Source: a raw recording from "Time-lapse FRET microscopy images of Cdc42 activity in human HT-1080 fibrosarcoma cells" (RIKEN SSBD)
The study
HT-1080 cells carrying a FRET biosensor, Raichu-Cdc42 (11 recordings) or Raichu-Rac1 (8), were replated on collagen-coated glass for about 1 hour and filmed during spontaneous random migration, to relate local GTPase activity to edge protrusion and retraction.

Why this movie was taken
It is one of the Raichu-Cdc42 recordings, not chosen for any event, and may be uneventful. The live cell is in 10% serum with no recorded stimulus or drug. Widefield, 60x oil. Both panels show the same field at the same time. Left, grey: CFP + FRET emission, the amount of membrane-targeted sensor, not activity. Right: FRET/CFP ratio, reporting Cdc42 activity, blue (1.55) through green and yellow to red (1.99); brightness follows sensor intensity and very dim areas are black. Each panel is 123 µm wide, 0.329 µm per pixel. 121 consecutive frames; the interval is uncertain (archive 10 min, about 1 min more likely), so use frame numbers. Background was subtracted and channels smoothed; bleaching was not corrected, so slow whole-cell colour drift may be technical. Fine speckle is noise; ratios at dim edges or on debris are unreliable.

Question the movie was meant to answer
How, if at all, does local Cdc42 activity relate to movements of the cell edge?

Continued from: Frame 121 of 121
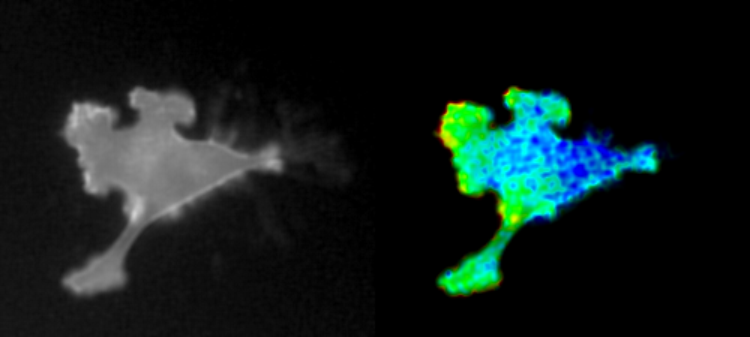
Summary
An HT-1080 cell crawls by building actin-driven lobes on collagen and pulling others back by contraction and adhesion release. Local GEFs and GAPs set how much Cdc42 is GTP-bound at each edge; the sensor reports that balance.

The cell never kept one front. It began elongated, with raised Cdc42 activity around its periphery (frame 1), turned sideways (frame 9), then abandoned that front (frames 12–18). It rebuilt one flank (frames 23–34) and reversed to the opposite, fibre-lined side by frame 39. It elongated with lobes at both ends (frames 57–63), replaced flank lobes (frames 65–78), and formed a front with an anchored tail (frames 86–96). Activity faded in that front, most of which collapsed by frame 103. The cell then reversed polarity (frames 107–113), its rear recoiled between frames 113 and 114, and it ended with activity concentrated in one dominant upper lobe and the stalk base. New lobes sometimes rose where earlier ones had withdrawn (frames 14, 59, 77, 99), but recently vacated ground beside the edge was re-entered no more often than other nearby ground, so this is not evidence of a spatial memory.

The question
The movie answers partly. Raised Cdc42 activity accompanies protrusion: it precedes most of the advance at frames 48–52, 60–64, 65–66, 76–78 and 96–99, but rises as small lobes already enlarge at frames 23–26. Averaged over the movie, activity rises slightly before a still edge jumps forward and peaks in the frame after. Local activity also matches the edge step just completed (rank correlation 0.53) better than the next one (0.39), although retraction that exposes the low-activity body may add to this. In breast cancer cells and fibroblasts, Cdc42 activity likewise peaks after edge velocity (PMC10297213).

The firmer pattern is loss of activity while a lobe is still extended, followed by collapse: frames 7–8, 16–18, 35–39, 66–69, 75–78 and 108–110. Still edges about to pull in by more than 2 µm lose activity over the preceding two frames, and about four in five then lie below the cell's edge average; edges that stay put show no such fall. Three other untreated cells show the same fall and the same lag. Exceptions include narrowing of an active lobe (frames 55–56), spreading as activity fades (frames 91–96), and activity without advance (frame 28). Cdc42 therefore correlates with, but does not dictate, edge movement. An uncertain interval and no perturbation leave cause open.

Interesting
1. Timing is asymmetric: activity falls one or two frames before abrupt retraction, yet peaks with or just after advance. Cdc42 may sustain lobes more than start them. The order is clear in four cells, the mechanism is not, and PDGF-stimulated fibroblasts kept Cdc42 active during retraction (PMC4766498). Switch Cdc42 off in extended lobes by optogenetic GAP recruitment and image faster, with a RhoA sensor.

2. The rear recoils about 25 µm between frames 113 and 114; activity there is then modestly raised, to about the cell average, and a knob flares into a fan by frame 121. Tension release may permit local GEF activation. Confidence is low: this is one event, and folded membrane could contribute. Sever tails by laser, with and without myosin inhibition, beside an inactive Raichu control.

3. Inactivation can span both prongs of a lobe and adjacent body while distant ends stay active (frame 76). A regional GAP or GEF domain may retire whole fronts. I am moderately sure of the pattern, not the mechanism. Map correlation distances across cells, then locally recruit a Cdc42 GAP or GEF by optogenetics.

